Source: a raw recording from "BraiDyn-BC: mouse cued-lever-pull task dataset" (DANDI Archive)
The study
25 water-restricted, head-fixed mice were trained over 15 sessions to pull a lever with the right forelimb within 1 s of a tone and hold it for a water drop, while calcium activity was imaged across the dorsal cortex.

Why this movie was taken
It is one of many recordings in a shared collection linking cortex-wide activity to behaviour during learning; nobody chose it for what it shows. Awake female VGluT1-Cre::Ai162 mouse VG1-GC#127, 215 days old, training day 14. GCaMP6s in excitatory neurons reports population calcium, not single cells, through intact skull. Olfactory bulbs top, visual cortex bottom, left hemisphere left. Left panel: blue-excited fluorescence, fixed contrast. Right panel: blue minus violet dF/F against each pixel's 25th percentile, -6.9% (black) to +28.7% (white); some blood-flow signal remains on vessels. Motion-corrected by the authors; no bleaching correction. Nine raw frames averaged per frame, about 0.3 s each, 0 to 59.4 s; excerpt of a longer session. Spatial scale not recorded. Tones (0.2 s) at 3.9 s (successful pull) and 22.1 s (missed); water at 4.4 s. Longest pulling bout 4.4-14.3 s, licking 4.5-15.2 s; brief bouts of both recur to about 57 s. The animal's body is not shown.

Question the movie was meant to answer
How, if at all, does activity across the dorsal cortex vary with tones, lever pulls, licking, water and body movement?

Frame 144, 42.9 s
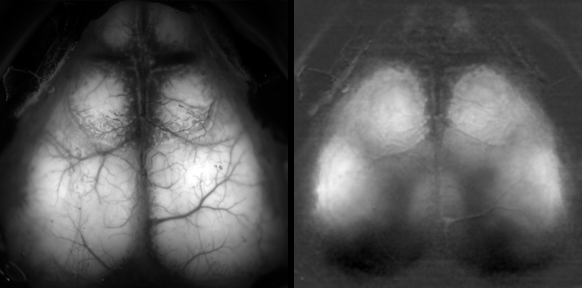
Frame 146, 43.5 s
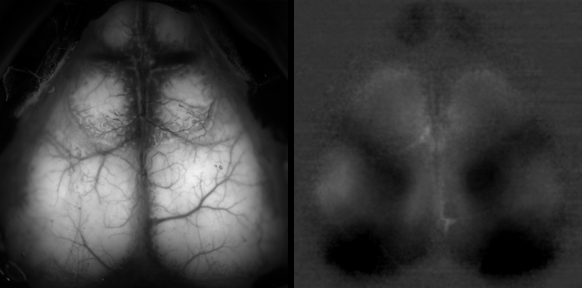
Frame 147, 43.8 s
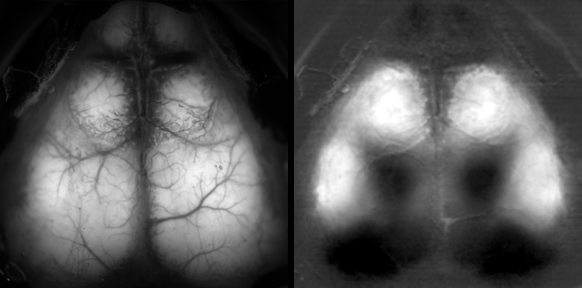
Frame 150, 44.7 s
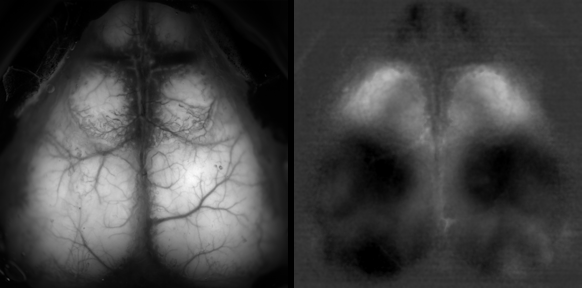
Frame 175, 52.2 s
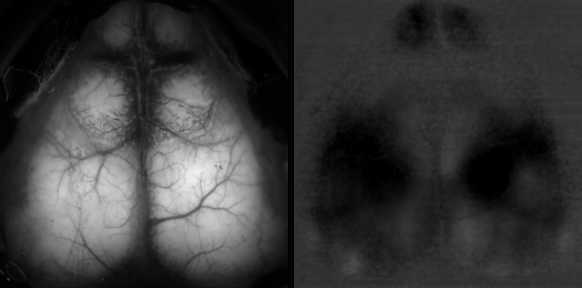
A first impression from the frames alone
Bursts without a recorded action are followed by a repeated sequence: burst, somatosensory trough with dim bulbs, paired anterolateral frontal crescents, then pull and licks. Two separate episodes share the same order. After the 43.8 s burst, parietal and somatosensory cortex sinks, the bulbs are low, frontal crescents appear at 44.4-44.7 s, and a pull with licks starts at 45.0 s. After the 51.3 s burst, somatosensory cortex reaches a deep trough at 52.2 s with dark bulbs, crescents appear at 52.5 s, and a pull with licks starts at 52.7 s. The burst-to-action delays are similar, about 1.2 and 1.4 s. The notes treat these bursts as unexplained and the crescents separately. Inference: the burst may be the first stage of a self-initiated action, or a failed attempt. In the rival reading it is an aberrant discharge whose after-depression is the trough and whose rebound is the crescents. Only two instances are seen.

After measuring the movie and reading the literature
Unexplained cortical flashes before pulls: link unproven
In two mice, seven of seven brief flashes of frontal and side cortex that came with no recorded pull or lick were followed by a lever pull 0.6 to 1.8 seconds later, but these mice pull every few seconds anyway, other time windows weaken the link, and the full sequence of flash, dip and frontal crescents was seen clearly only twice, in one movie.

The tests that would settle this, session-wide alignment, video and field potentials, could not be run, and several that could went against a fixed sequence.

What is seen: twice in this clip frontal and lateral somatosensory cortex flash on both sides with no recorded contact, and a pull with licks follows. Around each flash parietal/somatosensory cortex sinks, the bulbs are dim, and paired anterolateral frontal crescents appear before or with contact. Everything is in the uncorrected fluorescence with less than 0.1 pixel of shift. The first flash is a doublet, and both trough and bulb dimming begin before it ends. The second set of crescents peaks with contact.

The chain comes apart link by link. The trough precedes pulls that had no burst, and is deeper than random windows in 5 of 5 task movies by median. Clear crescents followed none of three bursts in the same mouse's day-11 movie. Only 11 of 71 pulls had a burst shortly before, and a resting mouse shows bursts with no pulls.

Burst followed by pull is the best surviving part: 7 of 7 isolated bursts, 3.5 expected, p=0.006. They come from two mice, six from one. The result depends on a window chosen afterwards: 0.3-1.2 s gives 5 of 7 (p=0.08) and 0.3-2.1 s gives 7 of 7 against 5.3 expected (p=0.11). Without the movie that suggested it, 5 of 5 (p=0.03); without tone-adjacent bursts too, 3 of 3 (p=0.15). A strict threshold leaves two.

What the burst is remains untested. Its map partly resembles contact-locked bursts, but selection by the same regions inflates this; with those regions excluded, bursts agree with each other at 0.55 and with 27 ordinary pulls at 0.27. Body load in the bursts' 2 s bins is low, 0.59 on average against 1.17 for contact-locked bursts, which counts against gross movement, though not a face twitch. An interictal-like discharge fits size and place, but the authors report none and the trough does not need a burst. My leading reading is a common pre-pull quiet state plus occasional bursts in a rhythmically pulling mouse, 45%; a covert or failed attempt, 28%.

PMC9671502, the nearest paper opened, already reports seconds-long pre-pull cortical dynamics, less movement before pulls, and the confound of repeated pulls. The source paper does not describe the sequence in the parts read. What is left as new is a suggestive, small and window-dependent burst-to-pull relation, cheap to test across the dataset. Excerpting to one minute could have produced the apparent repetition; averaging could not have produced the bursts.

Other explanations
1. Failed or covert attempt, or face/whisker movement (about 28%). For: uncoupled bursts resemble bursts that coincide with contact (43.8 s against 34.2 s r=0.91; group mean 0.65). That comparison is partly circular because both groups were picked by the same regions. With those regions left out, uncoupled bursts resemble each other at 0.55, 27 ordinary pulls on average at 0.27, and 8 of 27 pulls above 0.4. Against: body-movement load in the 2 s bins holding the seven bursts is low (mean 0.59, 19th percentile on average) against 1.17 (60th) for six contact-locked bursts. Two-second averages could hide a twitch and do not measure the face. Deciding test, face and paw video aligned to bursts, could not be run here.
2. Aberrant interictal-like discharge, trough as after-depression, crescents as rebound (about 20%). For: over 20% dF/F, full width 0.44-0.82 s, bilateral anterolateral pattern as in PMC5604087, low body load, also at rest. Against: trough begins before the final burst of episode 1 and occurs without bursts; several large bursts coincide with contact and are followed by raised somatosensory signal; the authors report none (Fig. S2, not viewable). Field potential recording could not be run.
3. First stage of a self-initiated action (about 5%). Against: 60 of 71 pulls lack it; crescents do not clearly repeat in day-11 movie.
4. Motion, bleaching, blood artefact (about 2%): a check speaks against.

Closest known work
Nearest opened: PMC9671502 (passages): self-initiated lever pulls follow stereotyped cortex-wide calcium changes over seconds, limb somatosensory most informative, body movements drop before pulls, and repeated pulls create oscillations. Same: pre-pull dynamics, reduced movement, rhythm confound. Differs: no discrete burst without contact in the passages read. Left as new: only the unproven burst-to-pull relation.
PMC8285666 (opened, passages): suppression of orofacial sensorimotor cortex then frontal activity before cued licking; whisker-cued, no preceding burst.
PMC5604087 (opened, passages): brief large bilateral anterolateral events in some GCaMP6 lines; Slc17a7-Cre;Ai95 negative; Ai162 not found in passages read; no link to later pulls.
PMC13738511 (opened, abstract only): phase of a resting rotational mode at the cue predicts a lever pull; no burst mentioned; dataset used not seen.
PMC12307678 (opened): source.

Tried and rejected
Trough as a specific burst after-effect: rejected, since it precedes burst-free pulls and began within the doublet. Crescents as a fixed stage: not supported; in the day-11 movie index values above 2.5 mostly fall during or after pulls, highest 4.5. Motion and raw-signal artefact: rejected. Body movement as a plain cause of the uncoupled bursts: load is low in their bins. My first similarity figures (0.65 against 0.14 for eight hand-picked ordinary pulls) overstated the contrast; all 27 pulls with detector regions left out give 0.27 against 0.55. The 40.2 s contact-locked burst does not match (r 0.11-0.24 or below). Tests needed but not possible here: session-wide alignment over 30 min and 25 mice, face/paw video, field potentials.

